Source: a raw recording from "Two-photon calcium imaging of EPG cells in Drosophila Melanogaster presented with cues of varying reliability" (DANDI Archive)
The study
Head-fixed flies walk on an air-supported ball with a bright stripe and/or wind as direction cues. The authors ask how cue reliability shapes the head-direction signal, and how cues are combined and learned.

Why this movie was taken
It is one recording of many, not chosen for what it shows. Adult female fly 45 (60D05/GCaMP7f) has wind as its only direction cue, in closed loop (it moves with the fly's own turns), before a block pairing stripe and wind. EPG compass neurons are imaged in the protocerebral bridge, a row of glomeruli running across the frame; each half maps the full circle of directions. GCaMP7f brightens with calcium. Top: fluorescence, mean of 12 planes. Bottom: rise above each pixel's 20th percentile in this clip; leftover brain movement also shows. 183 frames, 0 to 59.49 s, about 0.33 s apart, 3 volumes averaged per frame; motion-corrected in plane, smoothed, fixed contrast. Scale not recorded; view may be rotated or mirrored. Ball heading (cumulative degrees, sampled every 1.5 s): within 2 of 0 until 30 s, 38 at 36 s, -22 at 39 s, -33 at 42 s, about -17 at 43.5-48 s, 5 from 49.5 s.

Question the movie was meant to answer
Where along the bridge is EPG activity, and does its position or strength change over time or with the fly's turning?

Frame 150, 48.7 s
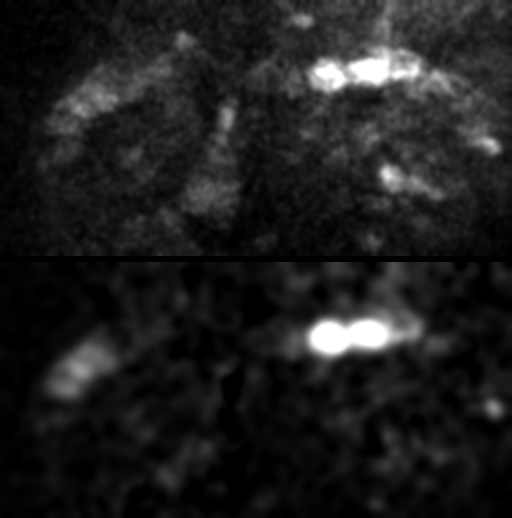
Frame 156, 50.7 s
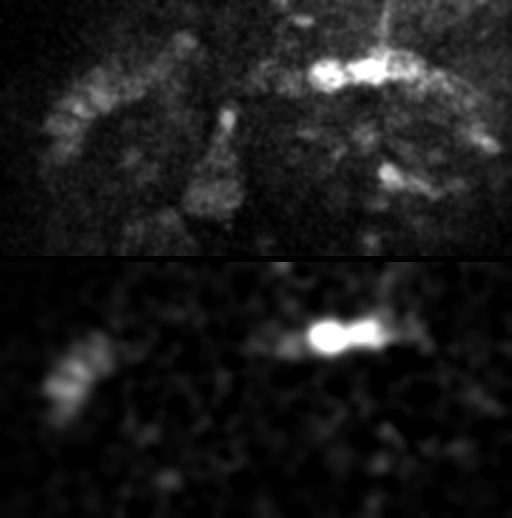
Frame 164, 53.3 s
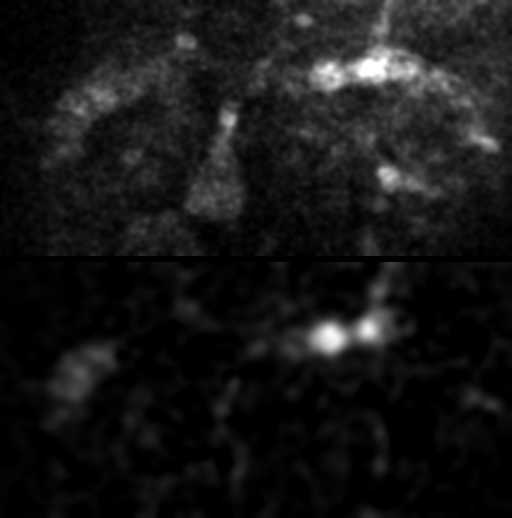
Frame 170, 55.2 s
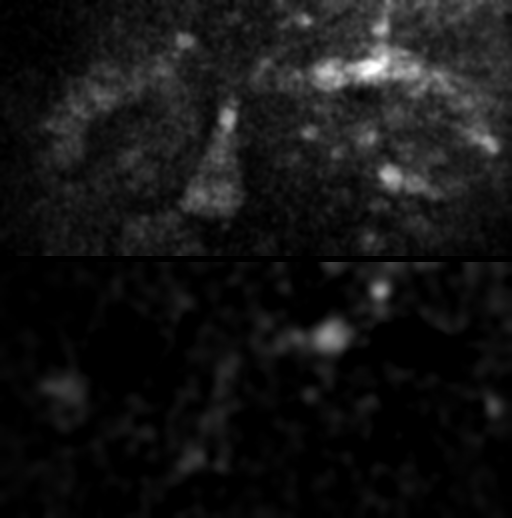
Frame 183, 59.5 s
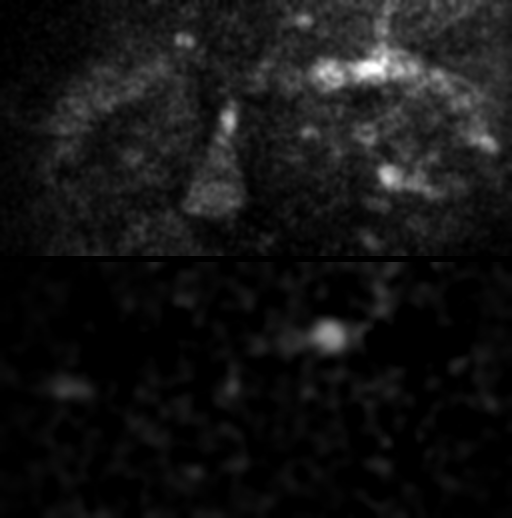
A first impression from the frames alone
The bump-to-heading offset stays changed after the fly returns to nearly its original direction. Seen: at 0-30 s, with the ball near 0, the bump sits mid-half. At 49.5-59.5 s, with the ball at 5 degrees, it sits in different glomeruli in both halves and the old ones stay silent. Structures below the bridge regain nearly their early appearance, so a lasting depth shift is unlikely. Established: sensory cues reach EPGs through plastic ring neuron synapses and normally stabilise the offset. Inference: closed-loop wind failed to restore the mapping for about 10 s, so it may be a weak anchor here, or its map was relearned or not yet formed.

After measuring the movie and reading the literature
Fly compass signal jumps when turning begins
In one fly that had not turned for 30 seconds, a faint compass signal jumped by more than a third of a circle within two seconds of the first few degrees of turning, and later came back to that new place when the fly faced almost its original way.

What could not be tested comes first. Wind position, walking speed, heading between the 1.5 s samples and separate planes are not supplied, so the cause is open, and the finding is one event in one fly (0 of 5 other movies repeat it; none offers the same situation).

The first reader's observation holds. The bump sat at index 55-56 (left) and 59-60 (right) throughout 0-30 s, and at 19 and 26 at 49.5-54 s, with the ball only about 5 deg away. Both halves moved by roughly 130-165 deg the short way. At the end old glomeruli were silent (0.02, 0.04) and new ones stood at 0.44 and 0.42.

The interpretation does not hold. The change happened as turning began, before the excursion. The old bump vanished between 30.1 and 31.1 s and the new one was present at 32.0 s, with about 6 deg of recorded turn. Phase then (+84/+69) is close to phase after the return (+78/+63). Failure of wind to restore the mapping after the turn is therefore not what these frames show.

My reading, at 0.45, is that the weak no-turn bump was loosely held and re-formed elsewhere as turning began. In the same fly's stripe clip the bump moved along both halves at 9-16 s with heading fixed near -79, then faded. Higher amplitude with turning speed is known (PMC9729112), and so is drift in darkness (PMC5440168).

Several measurements go against it. The bump kept its place in 2 of 3 no-turn stretches: for all 30 s before the jump and for 10 s at the end, where it faded without leaving. After the jump it tracked poorly: unchanged over heading 6 to 38, double near -33, offset strength 0.35/0.25 for the clip. A favoured position, or an unrecorded turn, could give the same picture.

Could processing create it? Averaging 12 planes mixes depths, and somata and bridge brightness changed mid-clip, so axial movement contributes something. Tissue outside the bridge returned to r = 0.988, and a matched shift in both halves is hard to get that way. Averaging three volumes blurs only about 0.33 s. The choice of one minute, the one with most turning of three, hides what came before and after. The same method finds good tracking where expected: 0.83/0.86 with stripe, 0.81/0.86 with both cues.

The nearest paper is the source, PMC12321575, which leaves immobile moments out of its accuracy measure and calls the still bump stable. What is left as new is a single example, of a known kind of offset instability.

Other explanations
1. First reader's account, wind failed to restore the old mapping after the turn, or relearning caused by it. Against: new phase exists at 32 s, before the excursion. A generally weak wind anchor is not excluded (other wind-only flies: 0.70/0.68 and 0.49/0.33). About 0.1 for the account as stated.
2. Favoured bump position during activity with little heading meaning. For: peak at L 19-20 and R 25-27 over heading 6 to 38 and still one of two peaks near -33. Against: at 45-48 s, heading -17, phase moved to +120/+99 and returned when heading rose to 5; sign agrees with the stripe+wind clip. About 0.2.
3. Heading record incomplete or wrong: a fast turn, ball slip or wind-motor lag between 30 and 32 s. Wind position is not supplied and bump movement looks larger than ball turn. About 0.15.
4. Depth change or sideways movement. Somata appear and the bridge darkens around 31-50 s, and a neurite above and a tail below the bridge still differ at the end, so some axial movement is possible. It does not readily silence old and light new glomeruli in matching phase in both halves. About 0.05.
Remaining probability: other or mixed causes.

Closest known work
PMC12321575, opened, nearest: same data set, variable offset under wind and stripe. Differs: moving periods only; says the bump is stable without movement.
PMC9729112, opened: EPG bump amplitude rises with rotational speed, partly through dopamine; mentions slow representational drift. Explains the weak no-turn and strong turning bump. Differs: no jump at turning onset in the passages read.
PMC5440168, opened: EPG bump drifts from heading in darkness, with larger shifts, citing earlier work. Differs: walking in darkness.
PMC10881393, opened: standing periods excluded from phase analyses.
PMC10060160, not opened (abstract): mouse head-direction drift and reorientation.
PMC8297946, not opened (abstract): model of sleep and fly head direction.
Left as new: only one example of a jump at turning onset with wind nominally present, not found in the text I read.

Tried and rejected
Vector strength of phase + heading in the main clip is low at every gain (0.35/0.25 at gain 1): it does not show good tracking, though heading spans only 71 deg and half the clip has no turning. In rec_15982009 phase after about 20 s is noise because the bump has gone. In fly 33 the two halves differ by about 93 deg in my phase mapping, so absolute angles are approximate. Lateral shift, lasting depth change and saturation do not explain the result well. Not run: still stretches in other flies one by one, a count of similar jumps across clips. Searches for drift at rest or resets at movement onset gave no direct report.

